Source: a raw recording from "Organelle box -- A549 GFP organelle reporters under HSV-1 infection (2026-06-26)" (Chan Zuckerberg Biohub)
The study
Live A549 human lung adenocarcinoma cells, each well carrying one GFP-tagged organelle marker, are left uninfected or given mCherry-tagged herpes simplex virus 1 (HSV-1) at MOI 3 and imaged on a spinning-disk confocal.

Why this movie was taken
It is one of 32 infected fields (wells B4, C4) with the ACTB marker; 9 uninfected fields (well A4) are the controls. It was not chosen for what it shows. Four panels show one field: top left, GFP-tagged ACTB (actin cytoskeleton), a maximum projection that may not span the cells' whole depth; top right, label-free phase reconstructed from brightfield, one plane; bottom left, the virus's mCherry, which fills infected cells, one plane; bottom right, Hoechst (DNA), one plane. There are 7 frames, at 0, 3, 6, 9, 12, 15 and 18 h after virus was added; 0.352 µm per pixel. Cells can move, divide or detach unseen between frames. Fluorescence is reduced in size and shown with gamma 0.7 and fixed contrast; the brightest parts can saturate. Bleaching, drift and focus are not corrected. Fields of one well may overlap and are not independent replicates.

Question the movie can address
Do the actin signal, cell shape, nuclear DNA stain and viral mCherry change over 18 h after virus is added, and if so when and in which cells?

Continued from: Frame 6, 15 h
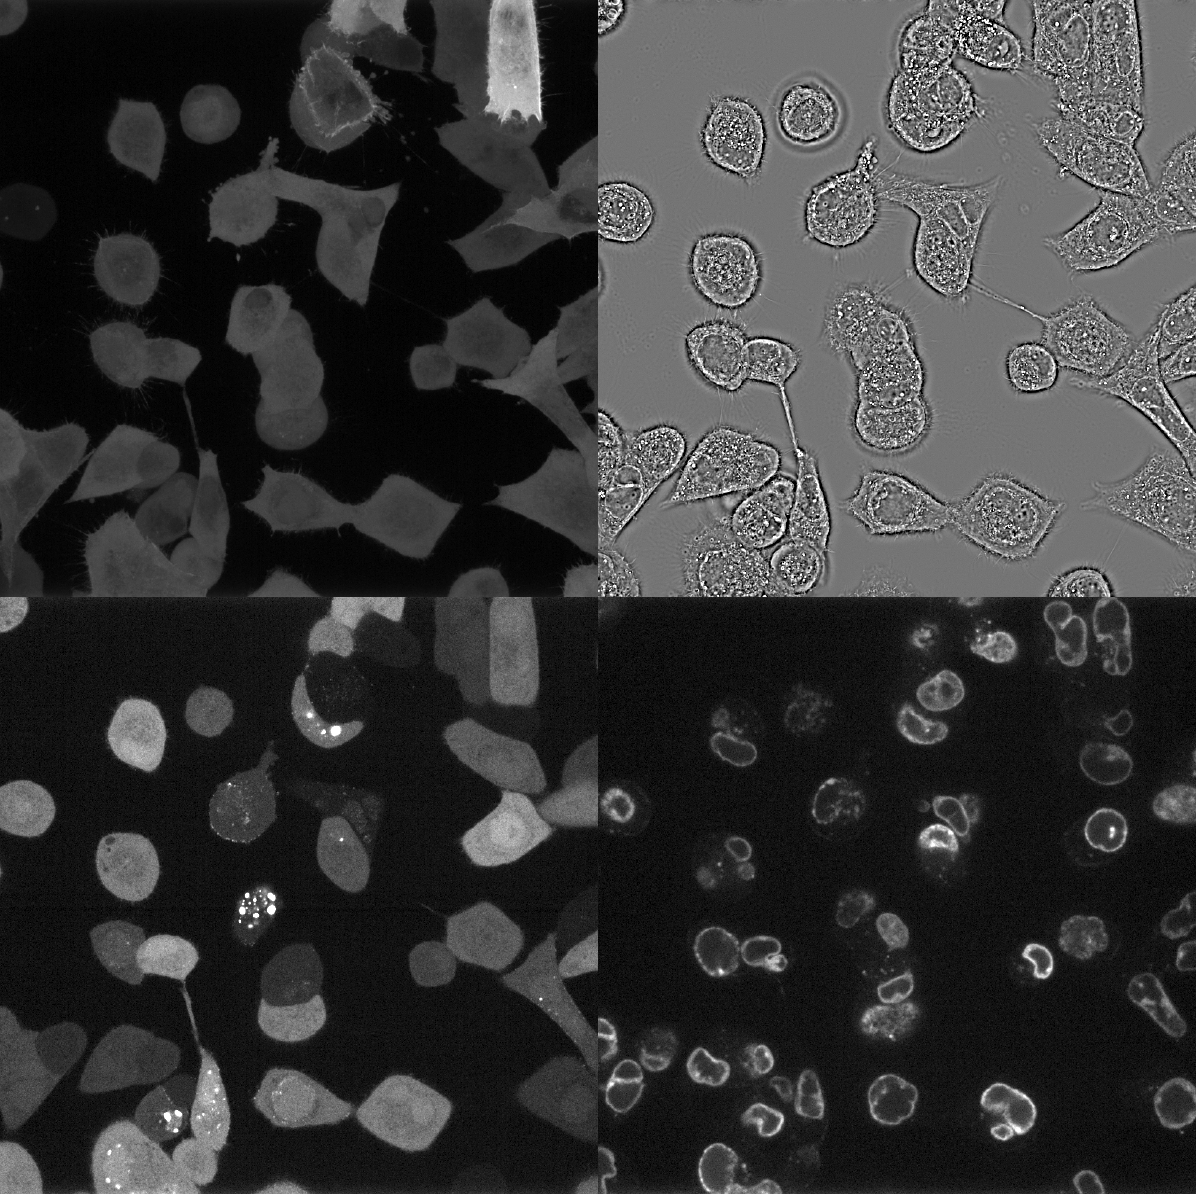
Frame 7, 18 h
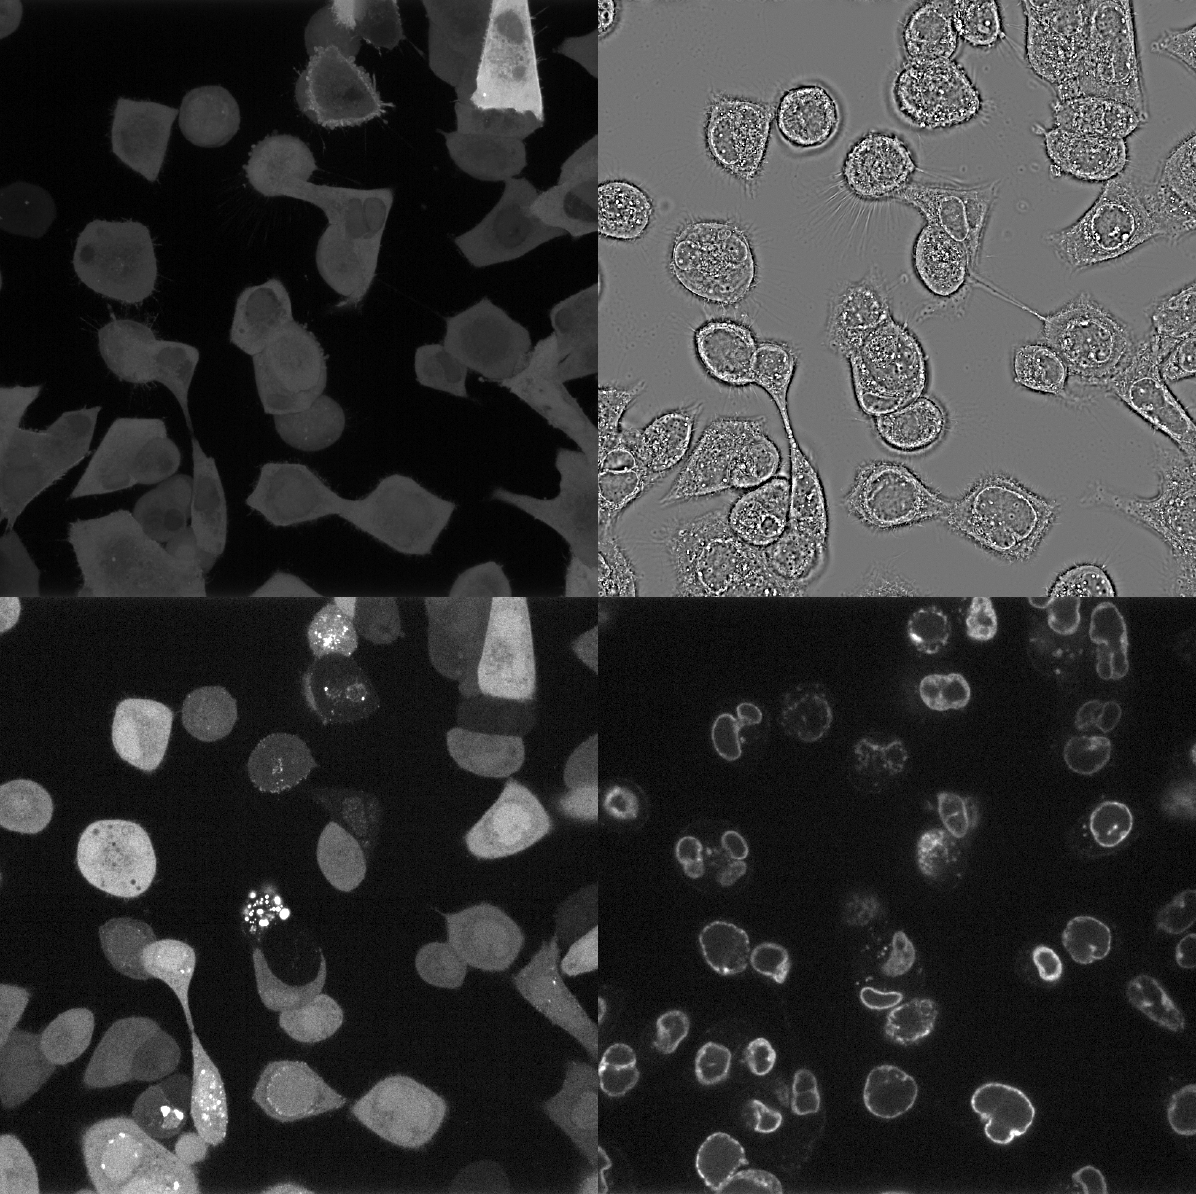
Viral expression is at its plateau in cell number, with mCherry over almost every nucleus, and most change is now late remodelling inside positive cells. The round left-hand cell, about 24 µm across at 15 h, widens to about 29 µm, brightens in mCherry, goes from a few to about a dozen small mCherry-excluding vacuoles and loses most of its actin spikes. Late cytopathic swelling could explain this, but its flatter outline could also be partial re-spreading. Chromatin displacement advances: in the cell beside the small isolated sphere, a patchy nucleus becomes a cleaner hollow rim, and the right member of the lower pair now has a large notched one.

The broad spread cell completes its collapse, its stalk giving way to fine radiating retraction fibres, with Hoechst left in patches.

The ruffled cell now contains faint mCherry and a punctate ring, so "resistant" looks less likely, but its neighbour's bright crescent has shrunk to a sliver, so overlap or uptake of its material is possible. In the central stack, another cell with only trace mCherry now indents a positive one. GFP-ACTB shows reorganised edges but no clear infection-linked loss, and no widespread lysis is visible by 18 h. Uninfected fields at 18 h hold spread cells with solid nuclei, some dividing, so the hollow nuclei and retracted cells here are infection-associated.

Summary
HSV-1 delivers its genome to the host nucleus, where, in other work, viral transcription and replication compartments displace chromatin and the nucleus then enlarges (PMC6832731). At 0 h these A549 cells form a flat, patchy sheet without viral mCherry. By 3 h many have retracted, though only two show faint mCherry. Expression then spreads out of step: about fifteen cells are positive at 6 h, about twenty-five at 9 h, nearly nine in ten nuclei at 12 h and almost all at 15-18 h. Oval, textured nuclei give way to hollow, lobed or notched Hoechst rims, prominent from 9 h, consistent with expanding replication compartments. Shape changes run both ways: some spheres re-spread as mCherry rises, while a broad spread cell, long positive, collapses at 15-18 h. Actin is redistributed among ruffles, spikes and retraction fibres, and remains mostly diffuse. By 18 h one enlarged, strongly positive cell contains about a dozen vacuoles, but widespread lysis is not visible.

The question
The movie answers most of this. Viral mCherry clearly rises, from none at 0 h to almost all cells at 15-18 h, with onset spread over at least 9 h; onset differences above 3 h are known from other work (PMC5671993). Chromatin also reorganises: hollowing is suggested at 3 h, in about a fifth of measurable nuclei at 6 h and most at 15-18 h, but not in the uninfected fields compared. It precedes detectable mCherry in some cells, not demonstrably in all. Cell cover falls from 88% to 74% by 3 h and 54% by 6 h, while three uninfected fields spread and divide. The retraction is therefore infection-associated, though rounding tracks mCherry poorly, can reverse, and the controls are one sparser well. Tracked cells lose roughly a third of their GFP-ACTB over 18 h, against about a quarter to 30% in uninfected fields, so most of the dimming need not be viral. Three-hour gaps limit cell tracking.

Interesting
1. Nuclei, dark in GFP-ACTB at 0 h, lose most of that contrast by 6-9 h (nucleus-to-cytoplasm ratio about 0.6 rising to 0.9), while uninfected nuclei stay near 0.55-0.6. Rounding, which puts cytoplasm above nuclei in the projection, probably contributes. Yet in the broad cell nuclear signal rises about 40% between 9 and 12 h while it is still flat, which favours actin entry. Confidence is moderate; confocal z-stacks and a nuclear-actin probe would test it.

2. Mutual indentation recurs: a ruffled, mCherry-poor cell presses into a positive neighbour from 9 h, then contains mCherry puncta at 18 h as the neighbour's crescent shrinks. In the central stack, another cell has intense puncta with little diffuse signal. Uptake of infected-cell material is possible, as are overlap and aggregation. Confidence is low; membrane labels, lysosomal dyes and faster 3D imaging would distinguish them.

3. Some rounded cells re-spread while mCherry rises from 6 to 9 h, so early rounding need not be terminal. The reversal is fairly certain, its cause unknown. Adhesion reporters and blocked viral replication could separate entry-driven from replication-driven effects.

